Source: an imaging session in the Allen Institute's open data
# Inhibitory cells near the surface of visual cortex climb while a mouse waits for something to change

A mouse early in its training watches a motionless pattern of stripes. It will get water if it licks when the stripes turn, but it keeps licking too soon, and each mistake postpones the turn. For about ten seconds the inhibitory neurons near the surface of its visual cortex stay fairly quiet. Then, with nothing new on the screen and often no change in walking speed, about two thirds of them rise together to a high level of activity. A small second group falls as they rise. When the stripes finally turn and water arrives, the second group responds and the high state collapses.

This slow exchange was the largest shared signal in the inhibitory network while the mouse worked. Beneath it, and most clearly in deeper cells, lay a steady and very accurate signature of the stripes, which outlasted the mouse's interest in the task.

## The circuit and the experiment

Inhibitory neurons in primary visual cortex come in several families. Parvalbumin cells inhibit the cell bodies of excitatory neurons, and somatostatin cells inhibit their dendrites. VIP cells mainly inhibit other inhibitory cells, especially somatostatin cells, which inhibit them in return. Layer 1, just below the surface, has its own cells, which inhibit the tips of dendrites.

In this 16-week-old male mouse from the Allen Institute, the calcium indicator jGCaMP8s was targeted to all inhibitory neurons, so the families were recorded together and cannot be told apart. Two-photon imaging followed 510 cells for an hour, at eight depths in a column 400 µm wide. "Upper cells" here are the 274 at 43–158 µm, in layer 1 and upper layer 2/3. "Deeper cells" are the 183 at 246–306 µm; the remaining 53 lay between. Activity is given as the percentage rise in fluorescence above a cell's baseline (ΔF/F), and differences as percentage points.

The task was the first stage of change-detection training in which water must be earned. A static grating stayed on the screen, without blank intervals, and now and then turned by 90°, moving among four versions labelled 0°, 90°, 180° and 270°.

For 27 minutes the mouse was eager and impulsive. It caught 87 of 89 scored changes, with a typical delay of 0.48 s. It also aborted 315 trials by licking early and licked on 8 of 13 sham changes. Its waits between changes therefore ranged from 7 to 58 s. It walked almost continuously for the first 23 minutes. At 27 minutes it quit, having earned about 0.9 ml of water, and licked after only 6 of the remaining 212 changes, although 17 came with a free drop. Waits shrank to about 8 s. The mouse went on alternating between running and sitting still, which lets running be separated from working.

## Upper cells rise during long waits

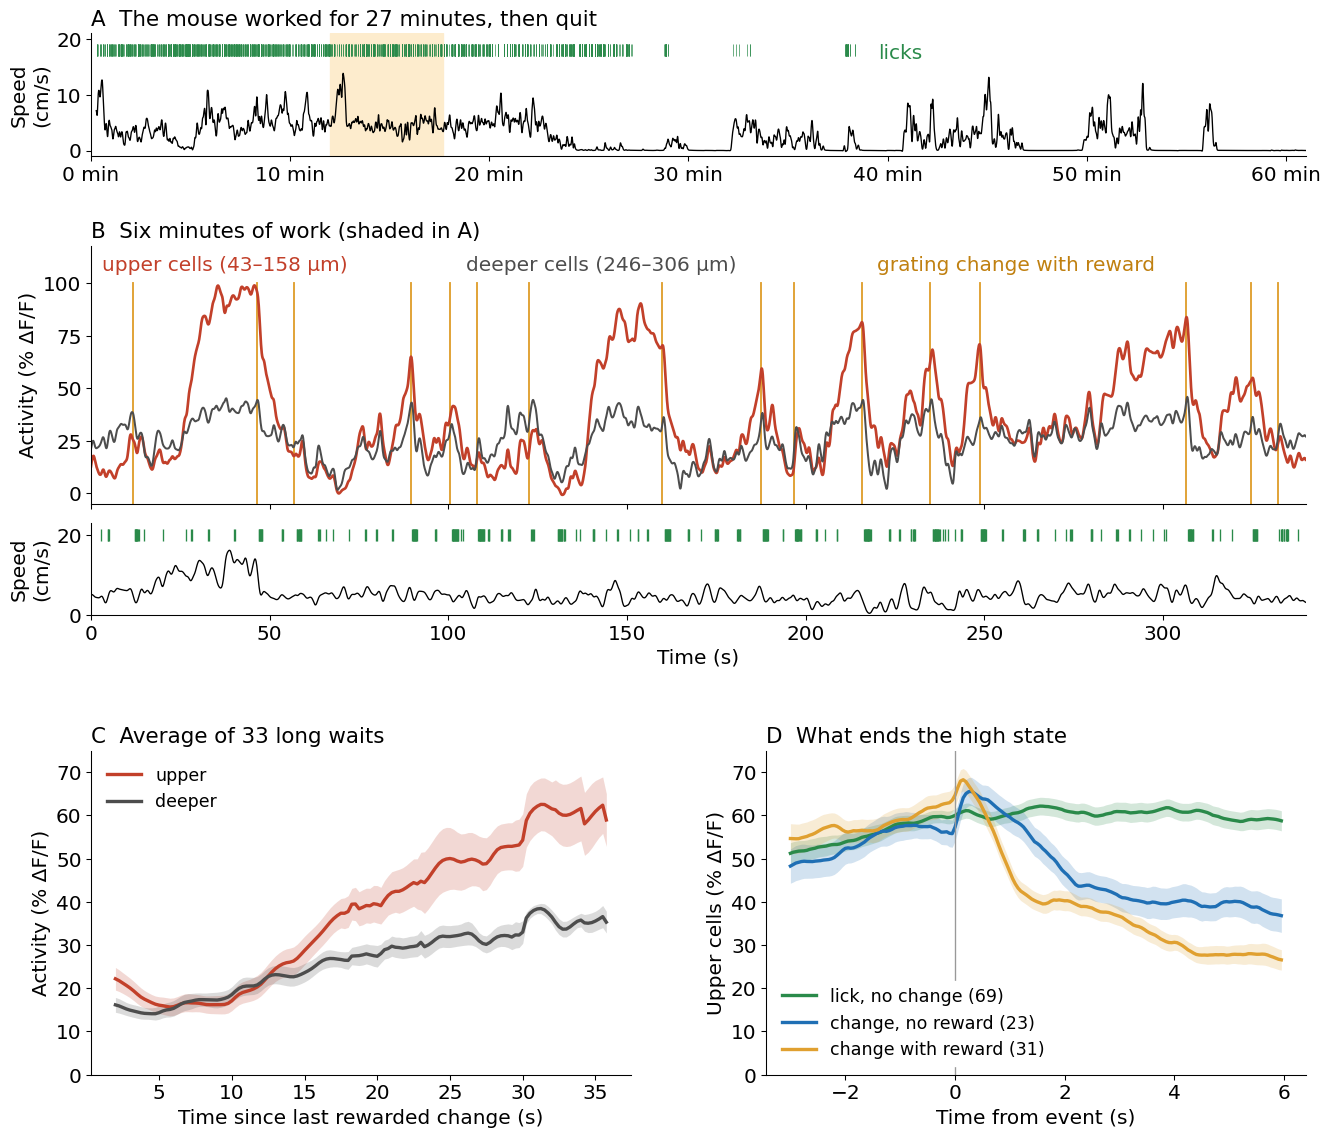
The working period held 33 waits longer than 18 s that followed a reward. Upper cells averaged 16% ΔF/F early in these waits (4–8 s in) and 50% in the last four seconds, and they rose in 31 of the 33 (panels B and C; shading is the standard error, and only 12 waits reach 30 s). Deeper cells started from the same 16% and reached only 29%. In all, 310 cells rose reliably, including 68% of upper cells and 45% of deeper cells. Each cell kept its part: the size of its rise in the earlier waits predicted its rise in the later ones with a correlation of 0.92.

Movement explains some of this. The mouse sped up from 3.5 to 5.1 cm/s over a long wait, which could end only once it paused its licking. Allowing for speed and licking cuts the upper cells' rise from 34 points to 22. But at moments when it walked at the same 4–6 cm/s, upper cells stood at 22% early in a wait and 54% beyond 20 s.

The rise belongs to the cell bodies. Their uncorrected fluorescence grew by 18%, against 7% in the surrounding mesh of axons and dendrites, the neuropil. It occurred with all four gratings, and both in cells that brightened and in cells that dimmed as the focus drifted over the hour.

The cells keep poor time, however. The average looks like a ramp, but single waits often held a quiet stretch, a climb and a plateau. In the 14 longest waits the midpoint of the climb came at a median of 22 s, with the middle half spread from 17 to 27 s. The network seems to enter a state that becomes more likely as the wait goes on.

## A rewarded change ends the high state

When upper cells were in a high state, meaning the top quarter of their working range, a rewarded change brought them from 61% to 31% within 3–5 s (panel D). Licking at an unchanged screen did nothing: activity went from 59% to 61%. A rewarded change, however, combines a new image, water and abrupt slowing.

It is tempting to read the state as an expectation of reward, discharged by water. Two observations count modestly against that. Its level before a change was unrelated to reaction time (rank correlation 0.07). And after quitting, changes that brought no water still lowered highly active upper cells, more slowly, from 57% to 40%. But high moments followed by no change also fell, to about 46%; only those well clear of the previous change, from a dozen waits, held their level.

High activity after quitting was also mostly of a different kind. Upper cells reached the high level during 28% of sustained running and under 1% of stillness, but typically only 5 s after a change, against 21 s during work. Deeper cells joined in fully (59%, against 36% during work), as in ordinary running. The ten long waits after quitting showed no reliable rise overall, although upper cells climbed in the four spent running. Reward expectation therefore remains possible.

A plausible mechanism combines an arousal-related drive with a visual brake. In other work, acetylcholine-releasing axons in cortex stay active through locomotion and long pupil dilations (Reimer and colleagues, 2016, Nature Communications). VIP cells in a later stage of this task ramp up between familiar images, ramp further when an image is omitted, and are suppressed when one appears (Garrett and colleagues, 2020, eLife). The rise here could be a much slower relative of that ramp, present before any rhythm of flashed images has been learned. That link is a guess. No pupil measurement was available, and mounting arousal or frustration could supply the drive.

## A small group does the opposite

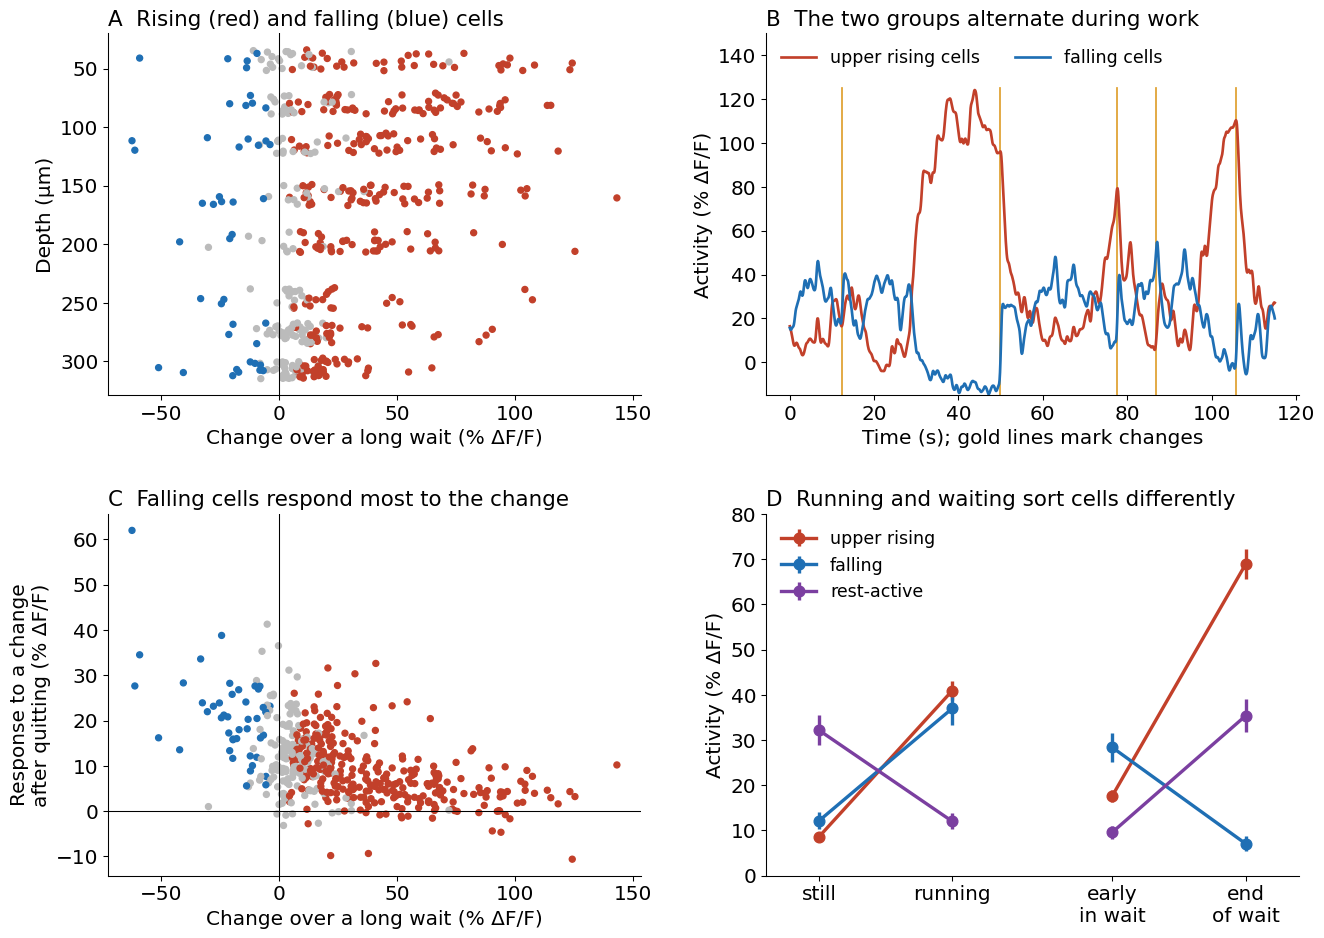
Forty-four cells, 9% of the total, fell during long waits, from 28% to 7% on average. They were scattered through all eight depths (panel A). While the mouse worked and walked, their mean activity mirrored that of the upper rising cells, with a correlation of −0.71 (panel B). Groups picked from the earlier waits remained opposed in the later ones. When the mouse sat still after quitting, the same two groups moved together, with a correlation of +0.45.

The strength of the opposition is uncertain, because it depends on removing neuropil light, which brightens during waits. In uncorrected fluorescence the two correlations are about zero and +0.80. Even so, 23 of the 44 cells dimmed reliably without any correction, while the neuropil around the group grew brighter.

The rising cells acted as one body across the column. Pairs of upper rising cells correlated at 0.55 when less than 75 µm apart and at 0.52 when more than 250 µm apart. A single pattern, nearly identical to the pattern of rises and falls during waits, carried 41% of the population's variance while the mouse worked and walked.

The falling cells were strongly visual. All 44 responded to grating changes. On the separate trials after quitting, their response averaged 21 points, against 8 in rising cells. Across the population, the more a cell rose during waits, the less it responded to a change (rank correlation −0.53; panel C). This is a continuum, and the groups are its two ends.

When a rewarded change ended a high state, falling cells jumped from 4% to 29% within 0.2 s. Upper rising cells were declining by 0.3 s, before the typical lick and so before any water.

Mutual inhibition could produce this. VIP and somatostatin cells are known to oppose each other, and high-contrast gratings tend to drive somatostatin cells and suppress VIP cells (Millman and colleagues, 2020, eLife). On this reading, a fresh grating lets somatostatin-like cells hold the others down. As the image grows stale their advantage fades, and the rising cells take over. Any such brake weakened after quitting: falling cells stayed near 33% when upper cells were high, against 9% during work, and a second after their burst upper rising cells were no lower.

Both identities are guesses. The rising group is large and reaches into layer 1, so it probably contains several families. With the mouse still, it showed no clear sign of the reward response reported in most VIP cells during an auditory task (Szadai and colleagues, 2022, eLife), but those few rewards came mostly just before quitting.

## Running and waiting recruit cells differently

After the mouse quit, running raised the activity of 404 cells (79%), and ten random cells were enough to tell running from stillness 92% of the time. Broad recruitment of inhibitory cells by running in front of a visual stimulus is well known (Pakan and colleagues, 2016, eLife).

But running did not sort the cells as waiting did (panel D). Running added more in deeper cells than in upper cells, 33 points against 23, the reverse of the depth order for waiting. Of the 44 cells that fell during waits, 39 were excited by running. A cell's running effect only weakly predicted its waiting effect (rank correlation 0.27).

The oddest cells were 33 that preferred rest, averaging 32% when the mouse was still and 12% when it ran. Twenty-six of them lay within 114 µm of the surface. One would expect such cells to fall further during a long wait, as the mouse sped up. Instead they rose from 10% to 35%. Twenty rose reliably and none fell reliably.

Inhibitory subtypes that favour rest are known, and they express more of the receptors through which acetylcholine inhibits a cell (Bugeon and colleagues, 2022, Nature). That could explain why running suppresses these cells, but not why waiting excites them. One possibility is that they follow the falling cells in reverse, since those are quiet both at rest and late in a wait. Either way, more or less of a single arousal signal does not easily account for this network.

## The response to a change survives quitting

A change of grating produced a brief burst in 432 cells (85%) and suppressed only 13. The population began to respond within about 50 ms, peaked near 0.35 s, and had lost half its signal by 1 s. The median burst was twice as large in deeper cells as in upper cells, 11.5 points against 5.4. This may reflect stronger feedforward excitation close to layer 4, where most input from the thalamus arrives, or a different mix of families.

Ignored changes drove the cells at least as well as rewarded ones. In the first 0.1–0.3 s, before most licks, the mean burst was 9.6 points for 205 ignored changes and 6.9 for 92 rewarded ones. Much the same cells took part (correlation across cells 0.86). With the mouse still in both cases, the values were 9.9 and 8.7 and did not differ reliably. Because the ignored changes all came later, engagement and time in the session are entangled. Even so, the visual signal plainly kept reaching these cells after the mouse stopped acting on it. The likely cause of quitting is satiety, since the mouse ignored 16 of the 17 free drops.

## The cells hold a lasting, stable signature of the grating

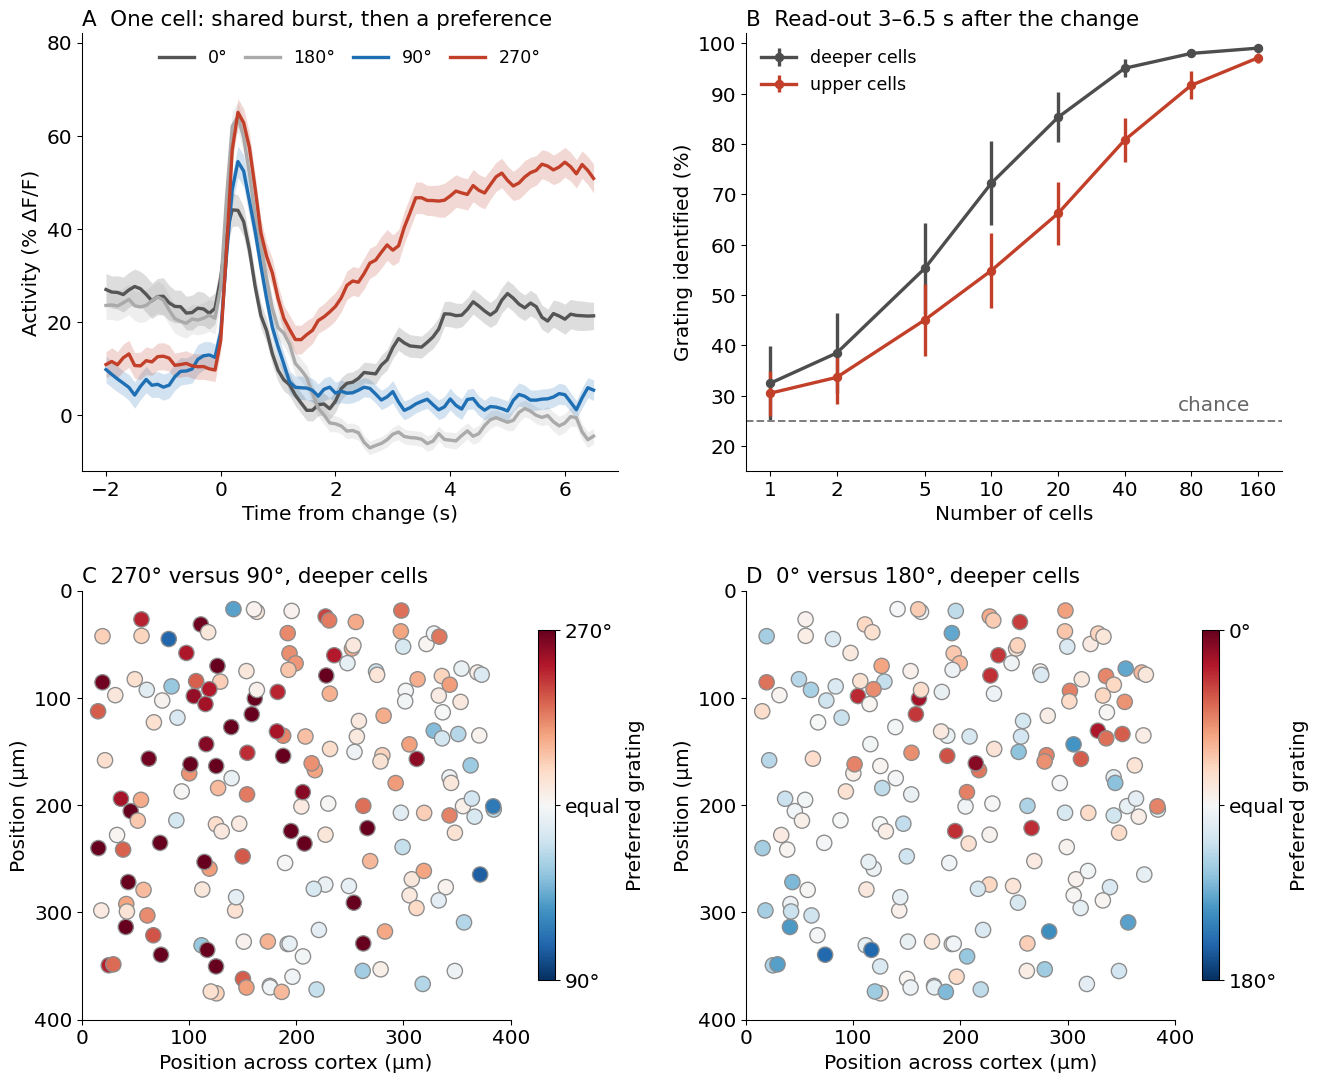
The cells did not fall silent to an unchanging image. Between 3 and 6.5 s after a change, 393 cells (77%) still distinguished among the four gratings, after allowing for running. They included 89% of deeper cells and 69% of upper cells.

The burst itself already identified the grating on 91% of trials, but preferences grew after it had passed. Panel A shows a striking case: the cell responds to every change, dips, and then climbs again for its favourite grating. Among 152 strongly selective cells, the gap between the preferred grating and the one 180° from it grew from 5 points at half a second to 22 points at five seconds, measured on trials not used to choose the preference. A slow indicator adds to such growth but would not by itself make a dip and a second climb. A brief, broadly tuned volley followed by weaker, more selective, continuing input would.

From this late activity, the whole population identified the grating on 99% of held-out trials, where guessing gives 25% and running speed alone gave 31%. Twenty random deeper cells reached 85% and forty reached 95%. The same numbers of upper cells reached 66% and 81% (panel B). At the end of waits longer than 20 s, the grating was still read correctly in 30 of 31 cases, so the signature survives the rise of the upper cells.

It also survived quitting. A read-out learned while the mouse worked was 98% correct afterwards, and equally accurate in the reverse direction. Of 260 cells that were selective during work, 77% kept the same favourite grating, close to the 81% obtained when trials were divided at random. Behavioural state moved the cells' overall activity a great deal and their preferences very little.

## Much of that signature seems to be where the stripes lie

The 90° and 270° gratings have the same orientation, as do 0° and 180°. A cell that cared only about orientation would treat each pair alike. Yet 337 cells (66%) distinguished the members of at least one pair. Fewer, 243 (48%), distinguished the two orientations, and 197 of those favoured the 90°/270° pair, largely because 270° alone was the favourite of half the selective cells. In the median selective cell, orientation accounted for only a fifth of the variation among the four responses.

Turning a grating through 180° can move its light and dark bars to different places on the screen. That is the probable explanation, although the displayed images were not available to confirm it. It predicts that preferences should be laid out across cortex, since neighbouring cells look at neighbouring parts of the screen.

They were (panels C and D). Among cells that told 270° from 90°, 86% preferred 270° in the third of the column at one side, and 43% did in the third at the other. The preference between 0° and 180° varied along a different direction, about 120° from the first, roughly as expected for bars at right angles. Both gradients were modest, with correlations of about 0.3 with position, but exceeded 99.9% of shuffled maps. Both kept their direction before and after quitting. Orientation preference showed no such gradient (0.04).

The neuropil carried the same two gradients more cleanly, with correlations of about 0.7, and identified the grating as well as the cells did. Stray light from it is unlikely to be the whole source: the cells' gradients survived subtracting it in full.

Inhibitory cells are thought to pool input from many nearby excitatory cells. In the mouse those neighbours prefer assorted orientations but view nearly the same place. Pooling would therefore blur orientation and preserve position, leaving a coarse inhibitory imprint of the stripes on the cortex.

## What one session can show

In this mouse, inhibitory cells in the top 300 µm of visual cortex carried two things besides a strong running signal. Deeper cells gave the clearest report of what was on the screen and when it changed, whether or not the animal cared. During work, upper cells were dominated by a slow state that came with movement, grew during long waits and was cut short by a rewarded change.

Excitatory cells were not recorded, so the effect of that state is unknown. If VIP cells dominate it, it could release excitatory dendrites from inhibition; if layer 1 cells do, it could inhibit them further. Nor can one session show that the state depends on learning. A mouse that stops licking early will seldom have to wait half a minute, so early training may simply expose something the circuit does whenever an active animal faces an unchanging scene.

